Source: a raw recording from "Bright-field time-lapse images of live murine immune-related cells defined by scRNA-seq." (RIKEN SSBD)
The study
The depositors filmed single live mouse cells without labels, then isolated each with an automated cell picker and used single-cell RNA sequencing to assign its type. One set covers three cell lines (T cell, leukemia, hematopoietic progenitor), apparently imaged as a mixture (inferred from the file name); the other covers primary blood CD4+ T, CD8+ T and B cells.

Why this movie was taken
It is one of many recordings that pair a cell's appearance over time with its sequenced type; it was not chosen for any event. This cell was assigned to the leukemia line. Greyscale bright field, one focal plane, Nikon Ti2-E inverted microscope, 20x objective; brightness is optical contrast and depends on focus, not a reporter. 30 frames, 1 min apart, 0 to 29 min. The field is a 32 x 32 µm crop, enlarged 4x to 0.08 µm per pixel, with fixed contrast. The crop appears re-centred on the cell in each frame (inferred), so travel cannot be measured and surroundings may shift. Any other cell in view is of unknown type. No treatment or stimulus is recorded; medium, temperature and substrate are unknown.

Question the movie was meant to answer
What do this cell's shape, outline and internal texture look like over 29 min, and do they change?

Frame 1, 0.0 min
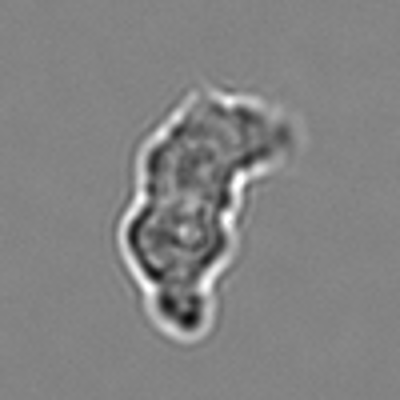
This is a single mouse leukemia-line cell, identified by its RNA profile. Blood-lineage cells of this kind are normally shaped by a thin actin-myosin cortex under the membrane. In other leukocytes, actin polymerisation pushes thin protrusions out at the front, while myosin II squeezes the rear into a knob called the uropod, with the nucleus, the stiffest organelle, carried between them. The recording applies no known stimulus, so it asks how much this cortex remodels by itself over 29 min. With no label, contrast comes only from refraction and focus.

At the start the cell is already strongly polarised rather than round, about 20 µm long and 8 µm across the body. One end spreads into a broad, low-contrast region with a side lobe that fades at its tip, as a thin or out-of-focus protrusion would. The opposite end narrows at a neck into a compact, dense knob, probably a uropod, although a bleb could look similar. Shallow indentations along the flanks suggest uneven cortical tension. The continuous outline and textured interior argue against a lysed cell. The granular interior probably includes nucleus and vesicles, but no nuclear boundary is certain. Front and rear are inferred from shape alone here, since a single moment shows no travel.

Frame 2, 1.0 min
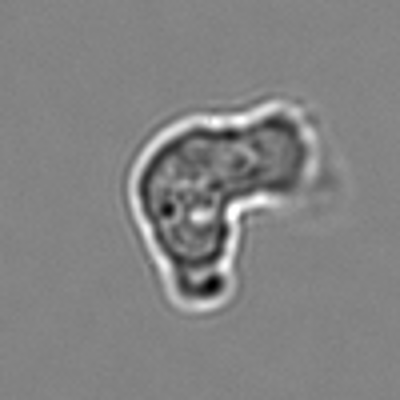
The cell is turning its front as it crawls: within one minute it has committed to the side lobe, given up the rest of its broad end, and advanced about 6 µm toward the lobe relative to the faint fixed background. The lobe has become a blunt arm about 6–7 µm wide, almost at right angles to the knob-bearing body, while the pointed corner beside it has been drawn in and rounded off. Actin polymerisation probably drives the arm, with cortical contraction pushing cytoplasm into it, though pressure alone could also inflate such a lobe. The arm's end is smoother than the granular body, as expected if a dense actin network keeps organelles out, and a faint veil beyond it may be a thin, out-of-focus lamella.

The knob and neck persist opposite and were carried forward about 6 µm, so the knob trails a moving cell. That favours a uropod over a short-lived bleb and makes the lobed end the front. The outer flank has lost its indentations and now curves smoothly, suggesting more even tension there. A sharp dark granule and a brighter spot inside may be vesicles entering focus, not new structures.

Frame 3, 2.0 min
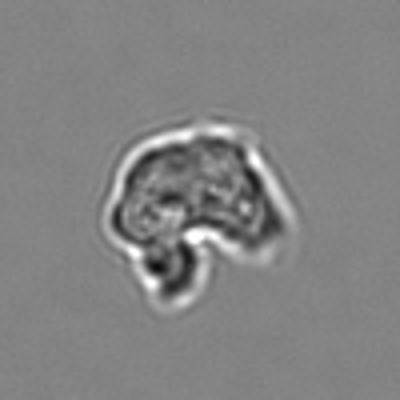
The cell is hauling its rear up behind the arm. The knob moved forward about 5 µm in this minute while the arm's tip mainly swung toward the knob's side, so the cell advanced about 5 µm and the segment between arm and knob shortened. Arm and body have merged into one dome about 14 µm long, curled around a concave inner side. Granular texture now nearly reaches the front, and the smooth zone has shrunk to a narrow, tapering tip. Any organelle-excluding actin network there was therefore short-lived or has thinned.

The knob has persisted for a third frame and its stalk is longer, now about 5 µm, set off by a sharp constriction beneath a bulging shoulder. A knob drawn after an advancing body strengthens the uropod reading. In neutrophils, pulling in the uropod depends on RhoA-driven myosin contraction (PMC3808352), and the same force probably acts here, although the cell rotating or tilting could exaggerate the stalk. The nucleus may lie in the dome, but its edge remains unclear, and the earlier granules cannot be matched confidently.

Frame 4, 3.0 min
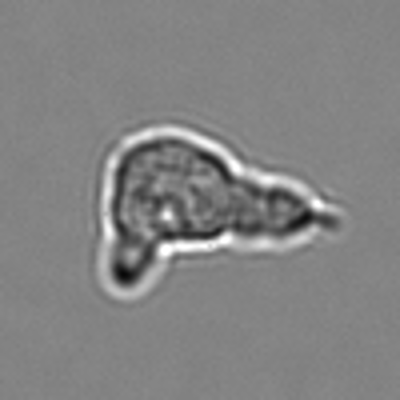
The cell is now extending its front while its rear stays put: the arm's tip has run out about 8 µm over the background, but the knob has moved less than 1 µm. This splits the cell into a bulky body and a slender arm. The bulk sits beside the knob as a rounded mass about 9 µm across, while the arm has narrowed to about 4 µm, taking the body from about 14 to 18 µm long. The stiff nucleus probably lies in the rounded mass, with the shoulders where the arm begins marking a cortical constriction, though no nuclear edge shows.

The arm has uncurled, and its blunt veil has given way to a thin process about 2 µm long. By shape alone, a granular, tapering arm ending in a thread could be a retracting tail, but this tip advanced, so it is a leading protrusion, probably driven by actin. Reaching out first and bringing up the rear later is a common amoeboid gait.

The knob has become smaller and more tapered and lost its sharp neck, so its contents have probably partly drained into the body. Its fixed place behind an extending front still fits a uropod.

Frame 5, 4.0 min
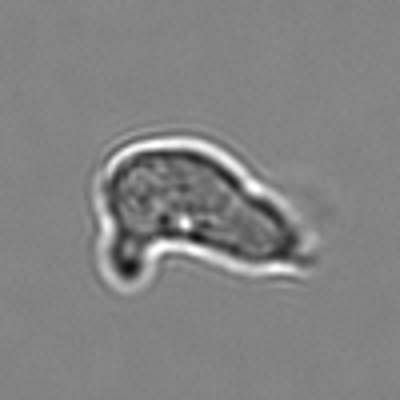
The cell is bringing up its rear and refilling the arm, undoing much of last minute's split into bulk and slender arm. The knob, nearly still a minute ago, has advanced about 5 µm while the front gained less, so the body is shorter and the whole cell has moved about 4–5 µm. The arm has thickened from about 4 to 5–6 µm, and the shoulder on the concave side has smoothed away, leaving only a shallow one on the outer flank. Rear contraction has probably pushed cytoplasm forward as cortical tension at the arm's base relaxed. The body also curves toward the knob's side again.

A faint, patchy veil now lies beyond the arm's blunt end, beside a remnant of the thin process. This fits a thin, out-of-focus lamella at the front. The arm's interior is smoother too, from organelle-poor cytoplasm or possibly part of the nucleus.

The bright spot remains about 7 µm from the rear tip; if it is the same vesicle, it moved forward with the rear and not ahead of it. The knob persists, shorter and rounder, still consistent with a uropod.

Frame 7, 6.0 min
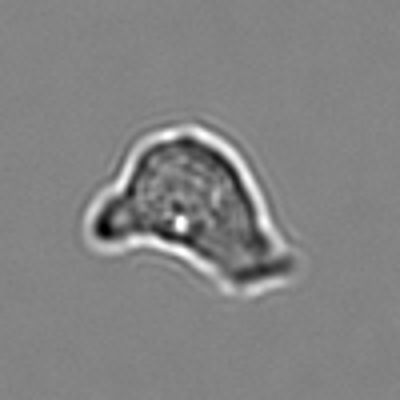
The cell has repeated its squeeze-and-refill cycle while crawling about 10 µm in two minutes, and it finishes with a broader front. By 5 min both ends had moved forward by 6–7 µm, and its bulk had gathered into a rounded mass about 11 µm long, with an abrupt shoulder before a short, ragged arm bearing thin processes. By 6 min progress had slowed to 2–3 µm, the shoulder had smoothed out, and the mass had become a taller dome running straight into the arm. Last minute's relaxation at the arm's base was therefore brief. Repeated contraction and release of the cortex there could explain this, as could a stiff nucleus pressing against it; curved lines inside the mass at 5 min hint at a nuclear edge, but could be optical rings.

The threads have given way to a dark, straight band about 5 µm long across the arm's end, probably a ruffle or folded lamella at the leading edge.

The knob has swung from roughly perpendicular to a more outward direction and now has a wider base, so its neck has probably loosened. The bright spot stays about 7 µm from the rear tip, probably one persistent vesicle, with no clear net flow relative to the rear.

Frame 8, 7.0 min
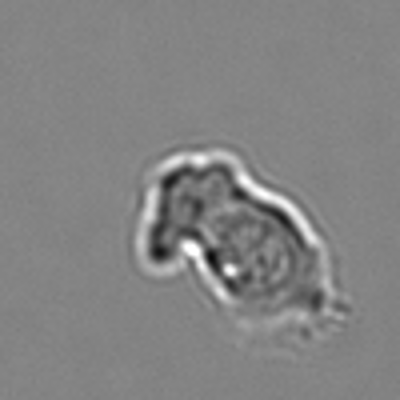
The cell has drawn up its rear and carried its bulk into the arm, completing a transfer that earlier squeeze-and-refill cycles kept reversing. The whole cell advanced about 8 µm in this minute, the knob about 9. The fullest part is now a rounded mass next to the arm's end, while the former dome has shrunk to a narrower, notched rear cap. The constriction between them is about 5 µm wide. Myosin II contraction at the rear probably drove this flow, with the notches marking cortex buckling as it emptied, although tilt could exaggerate the change.

Curved contours about 6–7 µm across inside the mass are the best candidate yet for the nucleus, though rings of optical origin remain possible. The bright vesicle, if the same one, lies beside the mass; its straight distance to the rear tip is still about 7 µm, but the path through the bent cell is now about 8 µm.

The dark band has opened into a faint, ragged veil about 7–9 µm wide with short spikes, probably a spread lamella with filopodia. It faces the direction of travel and the knob trails, now hooked beside a deep cleft, so front and uropod are well supported.

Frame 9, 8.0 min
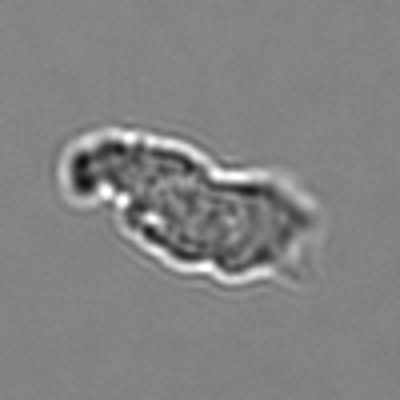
The cell has straightened out: the sharp bend between rear cap and arm is gone, leaving one axis with the dense knob at one end and the probable lamella at the other. It moved about 7 µm along that axis, the front running at least 8 µm ahead while the knob came on about 5, so it is now about 20 µm long and 7 µm across. The deep cleft has opened into a small notch beside the knob. The notched cap has flattened into a tapering rear, as expected if myosin II contraction pulled it in line while the front extended, though a change in tilt could contribute.

The bright vesicle, if the same one, now lies about 12 µm from the front instead of 7, but still 7–8 µm from the rear tip. It has moved forward with the rear, not with the front; it may be tethered near the flank cortex as the cell lengthens ahead of it.

Paired indentations mark a shallow waist, perhaps a cortical constriction. Curved contours ahead of it could be the nucleus, but remain ambiguous. The broad veil has shrunk to two pointed corners with a faint sheet between them, so the lamella has probably partly retracted or folded.

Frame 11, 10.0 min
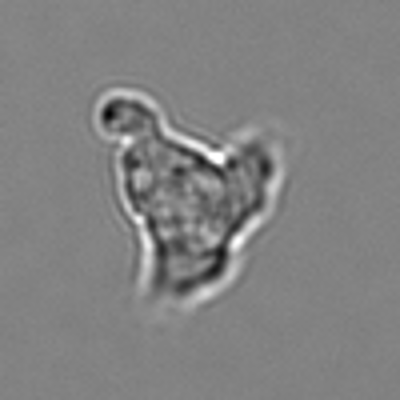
The cell has given up its single front and pushed out two lobes that point well apart. In models of amoeboid crawling, pseudopods compete for a limited actin pool until one wins and sets the direction (PMC12088397), and such a contest may be under way. At 9 min it was still a narrow cylinder about 21 µm long and had advanced about 8 µm, its lamella reduced to a thread and one flank scalloped by several notches, probably where the cortex was contracting or buckling. Within the next minute it moved about 8 µm again, shortened to about 16 µm and widened. The shortening came from behind: the knob surged about 11 µm, while the lobe nearer the old course reached only about 4 µm past the former tip. Rear contraction probably drove cytoplasm forward while actin polymerisation opened the lobes, though rotation could exaggerate the change.

Both lobes are smoother than the granular body and fade at their ends, as expected of organelle-poor protrusions. The body probably holds the nucleus, but no edge is clear.

The stalked knob persists and trails, strengthening the uropod reading. The bright vesicle, if the same one, is broader and dimmer, probably out of focus, but stays 6–8 µm from the rear tip, supporting retention near the rear cortex.

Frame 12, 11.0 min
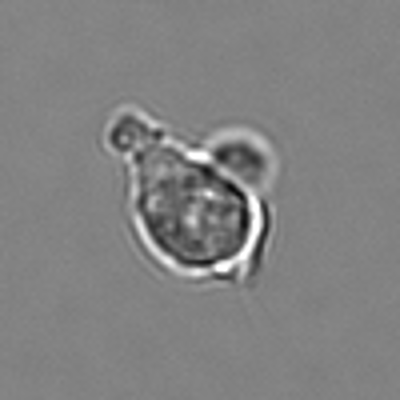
The cell has pulled in most of its split front and rounded up, so neither lobe became a lasting broad leading edge. The body is now a smooth oval about 12 µm long and 8–9 µm wide. The lobe opposite the knob is gone, probably because cortical contraction returned its cytoplasm to the body as actin support was lost. The cell still moved 5–6 µm, toward the side of the lobe that remains, so that side won the contest for this minute.

The remaining lobe has become a rounded bulb about 4 µm across, set off from the body by an uninterrupted boundary. This fits a bleb, where pressure pushes membrane off the cortex, but a protrusion lifted above the focal plane would look similar. Beside it, a thin strip about 6 µm long hugs the flank, probably a lamella folded or seen edge-on.

The knob persists but has shrunk to about 3 µm on a shorter stalk, so some contents have probably drained forward. A dim spot remains about 6 µm from it near the flank cortex, supporting vesicle retention there; sharper spots deeper inside may simply be entering focus.

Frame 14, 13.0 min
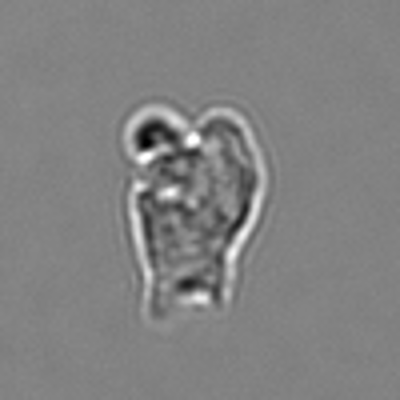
The cell has braked and turned: it tried one front and then replaced it with another on the opposite side. Its speed fell to about 2–3 µm/min, and by 13 min it was moving roughly at right angles to its earlier course, toward the new front. At 12 min a broad lobe, about where the bulb had been, ran into the body without a boundary, with granules inside and fine threads at its tip. This weakens my bleb reading and favours an actin-based protrusion that had been out of focus, although cytoplasm refilling a bleb remains possible.

By 13 min the lobe has rounded and lost its threads. The smooth far end of the body has opened into an arm about 6 µm wide whose end lies about 5 µm farther out, lengthening the cell from about 13 to 17 µm. Actin polymerisation probably switched on there, with rear contraction supplying cytoplasm. The arm's faint end and the dark-and-bright band across it fit a thin lamella with a ruffle.

The knob persists but now sits pressed beside the old lobe above a flank notch, probably where the cortex is constricting. A pale line crosses its base. A bright spot remains about 6 µm from the rear tip, again supporting vesicle retention near the rear.

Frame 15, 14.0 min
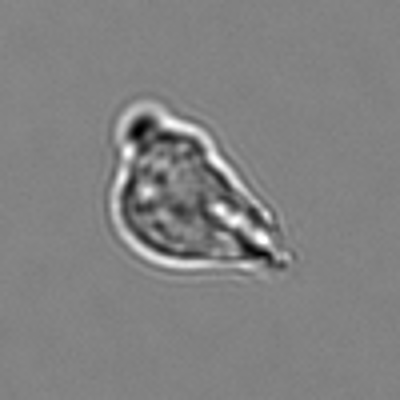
The cell has swung its front and nearly stopped, moving only about 1 µm. It has withdrawn the old lobe beside the knob, pulled in the blunt end of its broad arm, and now ends in a pointed cone turned 35–40° toward the flank where the old lobe lay. The cone's tip lies about 9 µm to the side of the arm's former end, so this is a change of direction and not just a narrowing. Strong paired bands about 6 µm long run along the cone. The thin lamella has probably swept sideways and pleated lengthwise into a ridge, or a new protrusion has replaced it; a ruffle seen edge-on after the cell rolled could look similar.

The rest of the body has become a smooth, rounded mass about 9–10 µm wide, and the flank notch has largely smoothed out, suggesting that cytoplasm returned there and cortical tension evened out. The nucleus may fill the mass, but no edge is clear.

The knob persists but is smaller and sits almost directly on the body, as if partly drained. A bright spot about 6 µm from the rear tip, near the flank cortex, again fits a retained vesicle.

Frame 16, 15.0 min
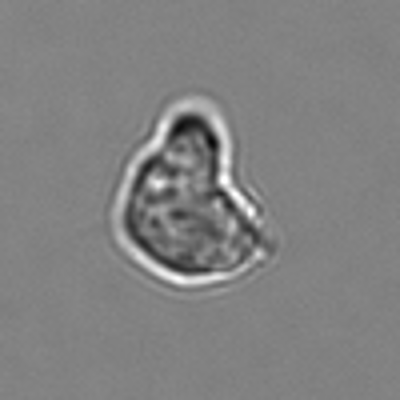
The cell has shortened from about 16 to 13 µm, mostly by drawing its rear in: the rear tip came forward about 4 µm, the pointed front slipped back about 2 µm, and the cell as a whole advanced about 2 µm. The cone's strong paired bands are gone. A straight flank with a short spur and faint parallel edges remains, and granular cytoplasm fills the rounded mass behind it, about 10–11 µm wide. Actin support in the lamella probably failed and cortical tension pulled it in.

At the other end, the compact knob has merged into a broader lobe: a dome about 4 µm wide, with a dark rim and granular interior, opens directly into the body. Since the tip advanced, the neck has probably relaxed as the knob was drawn into the body, though the knob could instead be partly hidden by rotation. The uropod's shape is therefore labile, even though this end still trails. A sharp inward corner beside the dome may mark local cortical constriction.

The bright spot, if the same vesicle, stays about 6 µm from the dome's end near the flank, so it was not swept into the lobe.

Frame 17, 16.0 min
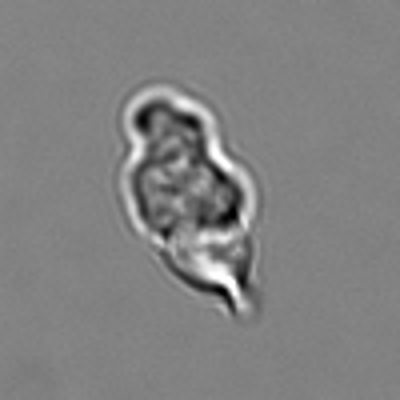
The cell has thrown out a thin, tapering sheet close to where the pointed front had just collapsed, lengthening from about 13 to 19 µm. The new tip lies about 9 µm beyond the old spur, the rear tip followed by about 3 µm, and the cell moved about 4 µm in the sheet's direction. The sheet is about 7 µm wide at its base and ends in a folded, bright ridge. A sharp border separates it from the granular body, as expected if a dense actin network excludes organelles. Its reversed contrast suggests it also lies at a different height from the body. The 15 min retraction was therefore brief, and actin polymerisation probably restarted there, though part of the sheet may have been hidden by tilt.

The body has narrowed to about 9 µm, while the dome at the other end has widened from about 4 to 5–6 µm above a shallow waist, so cytoplasm has probably flowed into it. By shape alone, a blunt dome opposite a pointed sheet could suggest that polarity is reversing, but the direction of travel keeps the sheet as the front and the dome as the rear.

The bright vesicle can no longer be identified confidently, so its retention near the rear is now untested.

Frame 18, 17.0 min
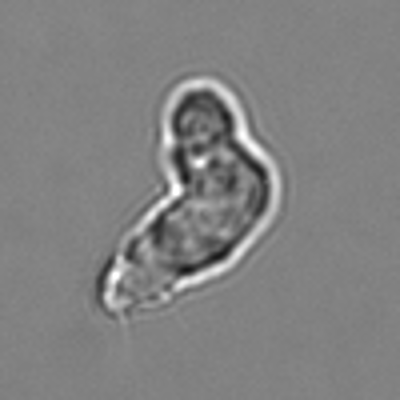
The cell has turned its front about 70° toward the other flank, so the pointed sheet has been replaced by a blunt, tapering arm about 5 µm wide at its end. The arm's end lies about 15 µm from where the sheet ended, and the cell moved about 5 µm toward it, so this is a real change of course. Whether the sheet swept across or was withdrawn while a new arm grew cannot be told at one frame a minute. Granular cytoplasm has flowed well into the arm, leaving only a short, clearer tip with ragged edges. Actin polymerisation has probably shifted to one side of the front while cortical contraction pushed the contents in behind it, although rolling could exaggerate the turn. The sharp inward corner on the concave flank fits cortical folding or constriction at the bend.

The dome opposite is rounder and slightly narrower, about 5 µm across, so it is becoming a distinct knob again. It shifted less than 2 µm, a steady rear behind a wandering front. A faint thread about 3–4 µm long at the arm's tip could be either a filopodium or a retraction fibre.

A bright spot has reappeared about 6 µm from the knob's end, near the concave flank. If it is the earlier vesicle, it was out of focus rather than displaced, again supporting retention near the rear.

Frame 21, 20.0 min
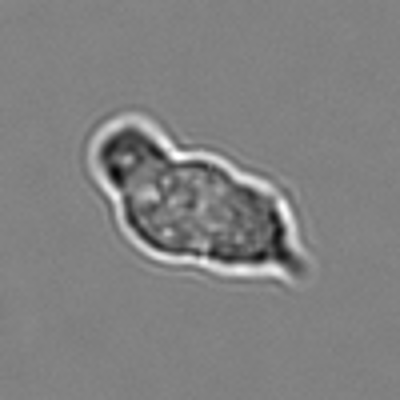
The cell has swung its front to the opposite flank, spread it, and then partly folded it back, all within three minutes. By 18 min the narrow arm had been pulled back about 7 µm and had swollen into a broad, rounded lobe, pinched from the body by notches on both sides. A corner on its outer-flank side lay toward the next front. By 19 min the cell was stretched to about 22 µm and had moved 5–6 µm toward a ragged, granule-poor veil on the new side. Actin polymerisation probably shifted there, though whole-cell rotation may contribute to the look. The body's faint outline suggests it had also flattened, or changed height relative to focus.

By 20 min the veil has collapsed to a short dark spike and the cell has shortened to about 18 µm with a thicker, scalloped outline, as cortical contraction after loss of actin support would produce. Net movement in this last minute was only about 1 µm. The spike could be a folded lamella or a retraction fibre.

The same end stayed at the rear throughout and has regained a neck, supporting a uropod that can lose and recover its shape. A pale patch again lies about 6 µm from its end, but a second bright spot inside the knob leaves the vesicle's identity uncertain.

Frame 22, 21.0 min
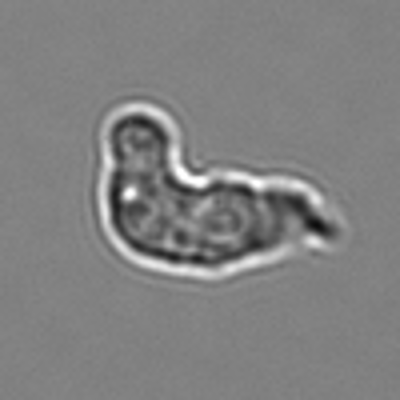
The cell has surged forward about 8 µm while bending into an L, so the contraction at 20 min was only a pause. Knob and front tip each advanced about 9 µm, so the rear kept pace with the front. The knob now stands on a stalk about 4 µm wide, almost at right angles to the body, with a smooth inner corner where the cortex has probably contracted along one flank; rolling could exaggerate the bend. The body has slimmed from about 8 to 6–7 µm while the path from knob to tip has lengthened to roughly 22 µm, so cytoplasm has probably been squeezed lengthwise.

A granule-poor segment now leads to a slanting dark band about 4–5 µm long with a faint edge beside it. This fits renewed actin-driven spreading with a folded lamella. Because the tip moved ahead, the retraction-fibre reading of the spike is weaker.

A sharp bright spot lies about 6 µm from the knob's end by the outer flank, probably last minute's pale patch refocused, though the spot then inside the knob could have moved here. Round contours about 4 µm across farther forward could be nuclear, vacuolar or optical.

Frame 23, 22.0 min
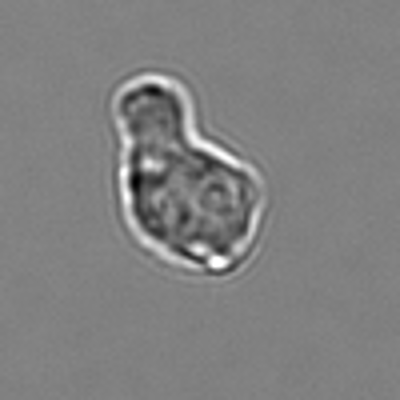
The cell has closed up from both ends within a minute and packed its contents into a compact body, so the renewed spreading at 21 min was short-lived. The body has widened from about 6–7 to 10 µm while the cell has shortened to about 16 µm, and the granule-poor segment and slanting band are gone. The front edge on the old course drew back about 4 µm and the knob came forward about 3 µm, leaving only about 2 µm of net movement. Loss of actin support followed by cortical contraction probably drove this, with the right-angle bend opening as cytoplasm refilled the inner corner. Two bright beads now sit on the margin opposite the knob, perhaps crumpled lamella membrane or a new ruffle; a faint edge nearby could be a remnant or a fresh start.

The knob kept its size, about 4–5 µm wide on its stalk, as it was carried forward, which supports the uropod reading. The bright spot, now broader, stays about 6 µm from the knob's end, again fitting a retained vesicle. The round contours persist, about 3 µm across and nearer that spot, making a real organelle likelier than an optical ring, though nucleolus or vacuole cannot be decided.

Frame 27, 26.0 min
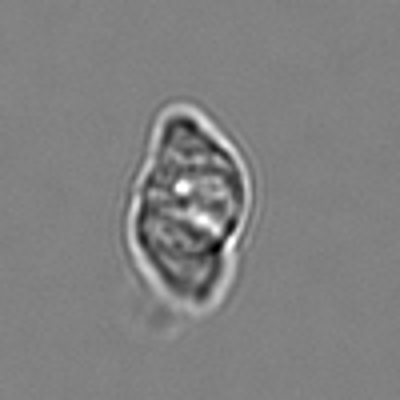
The cell tried a side front, abandoned it, rounded up, then rebuilt a front opposite the knob. It nearly stopped at 23 min, crept 2–3 µm/min to 25 min, and moved 5–6 µm in the last minute, always away from the knob and never toward the side lobe. At 23 min that lobe, about 4 µm wide, bulged from the flank near the knob, while a forked thread, possibly a filopodium or retraction fibre, marked the opposite end. By 24 min the lobe was only a low strip, and by 25 min the body was nearly round, about 11 µm across, with the knob shrunk to a dark stub. Cortical contraction probably emptied both into the body.

By 26 min the cell is about 16 µm long, with a blunt new lobe below an oblique band and flank notch, probably a cortical constriction or fold. A faint patch beyond the lobe may be an out-of-focus lamella. The knob has merged into a tapered rear, so the site persists although the neck does not.

The bright spot stays about 6 µm from the rear tip in every frame, strengthening the single-organelle reading. It now lies nearer the cell's axis, weakening my flank-tethering idea, unless the cell rolled. The round contours have gone, leaving their identity unresolved.

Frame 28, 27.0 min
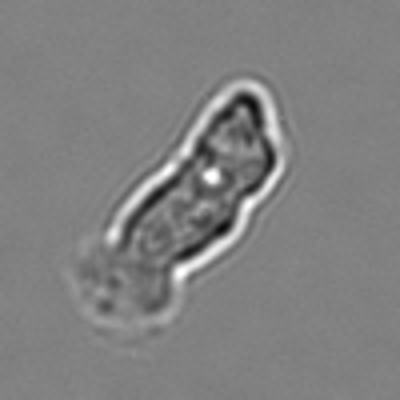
The cell has opened the rebuilt front into a broad, thin sheet and stretched behind it, going from about 16 to 22 µm long while its body slimmed from about 9 to 6–7 µm. It advanced about 6 µm: the front gained about 10 µm and the rear tip about 5, which is how it lengthened. Actin polymerisation probably spread the sheet while cortical contraction squeezed the body lengthwise, though rolling could exaggerate the slimming. The sheet is about 9 µm wide and 5 µm long, and the body's strong rim stops abruptly at its base, as expected where a thick body meets a thin lamella. It lies on the side where the faint patch was, supporting that patch as an early lamella. A few dark dots inside could be small vesicles or ruffle folds.

The oblique band has gone, so it was a transient fold. Shallow indentations now mark a waist near the bright spot, probably a cortical constriction. The spot is now about 7 µm from the tapered, neckless rear instead of 6, and about 14 µm from the front instead of 10, so elongation occurred mainly ahead of it. This again fits an organelle retained toward the rear.

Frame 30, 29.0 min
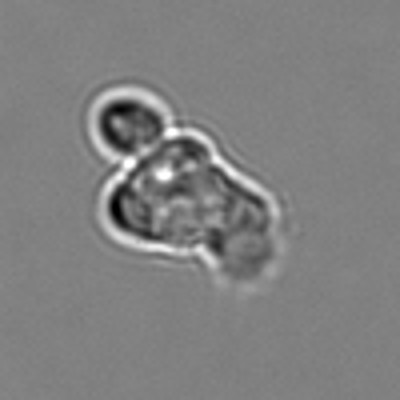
The cell has pinched its rear back into a knob and drawn it forward, while its broad front sheet folded up and turned about 70° toward the flank where the folds gathered. By 28 min the shallow waist had deepened into a neck, leaving a knob about 5 µm wide, and the visible part of the sheet had crumpled into ridges with short spikes; its far edge reaches the limit of the field. By 29 min these had gone, and a faint new lobe about 4 µm wide lies opposite the knob, ahead of a fuller body. The cell moved about 8 µm over the two minutes and the knob farther, so myosin II contraction probably formed the neck and pulled the rear up as actin polymerisation shifted sideways.

The constriction reformed at the waist, supporting a recurring uropod. A pale line now crosses its base, but a similar line at 13 min did not end in separation, and the knob was still carried along with the body, so detachment is not shown. The bright spot stays about 7 µm from the rear tip, just ahead of the neck.

Over 29 min, this cell therefore crawled about 130 µm, ending about 87 µm from its start, by rebuilding its front repeatedly ahead of a more persistent rear, with no evident division or lysis. Its nucleus was never resolved.

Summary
This unlabelled leukemia-line cell stayed strongly polarised and crawled throughout, with no recorded stimulus. Tracked against the faint fixed background, it covered about 130 µm and ended about 87 µm from its start, moving mostly away from a trailing knob. In other leukocytes, actin polymerisation extends a front and myosin II squeezes the rear into a uropod; the same machinery probably acts here but was not imaged. From 0 to 10 min it ran fairly straight at about 6 µm/min, alternately reaching forward (3 min) and hauling up its rear (2, 4, 10 min). It split its front at 10 min and rounded up at 11 min, then slowed to about 3 µm/min until 18 min and changed course with new fronts at 13, 14, 16 and 17 min. It surged at 19 and 21 min, nearly stopped at 23 min, and was almost round at 25 min. From 25 min it moved about 5 µm/min again, with a broad sheet at 27 min that folded by 28 min and a new lobe at 29 min. The rear knob merged into the body at 15 and 26 min, then re-formed at the same end.

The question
The movie answers the question clearly for shape and outline, and partly for internal texture. The cell is elongated and irregular, usually 13–22 µm long. It has a well-defined flank outline, a compact knob and an opposite end that often fades into thin or out-of-focus protrusions. All of these change from minute to minute: compare 0, 6, 13, 20 and 29 min, and the extremes at 25 min (nearly round) and 27 min (stretched). Travel explains much of the change: the cell lengthens when the front outruns the rear and shortens when the rear catches up or the front folds. The interior stays granular, and one or more bright spots recur, but focus and rolling limit any claim of real change. The nucleus is never resolved. One cell cannot define its type: of three other cells of this line, one also crawled with a knob and thin sheets, while two stayed round and moved only about 1 µm.

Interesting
1. The front turns over within minutes, while the same end keeps trailing through several changes of course. This could mean rear contractility holds the polarity axis while fronts compete. I am confident of the pattern, less of the mechanism. Image F-actin and myosin II reporters in 3D, then inhibit Arp2/3 or ROCK.

2. A bright spot recurs about 6–8 µm from the rear tip, even when the front lengthens (26–27 min). It could be a lipid droplet, or a vesicle held near the centrosome, which lies behind the nucleus in the uropod of migrating T cells (PMC2808253); lysosomes also gather at the uropod in dendritic cells (PMC8184920). Confidence is low to moderate, because its identity was uncertain at 10–12, 16 and 20 min. Label lipids, lysosomes and centrosomes, then depolymerise microtubules, with a ROCK inhibitor as a control because nocodazole alone activates RhoA and destabilises the uropod (PMC2808253).

3. The knob ends larger, about 5 µm across, with a pale line across its neck at 29 min. It may be a tightly constricted uropod or about to shed a fragment; an optical fringe or rotation is equally possible. A similar line at 13 min was followed by the knob merging back, which favours a uropod still joined to the body. Confidence is low. Film longer with a membrane dye and z-stacks, and photobleach the knob's cytoplasm to test continuity.

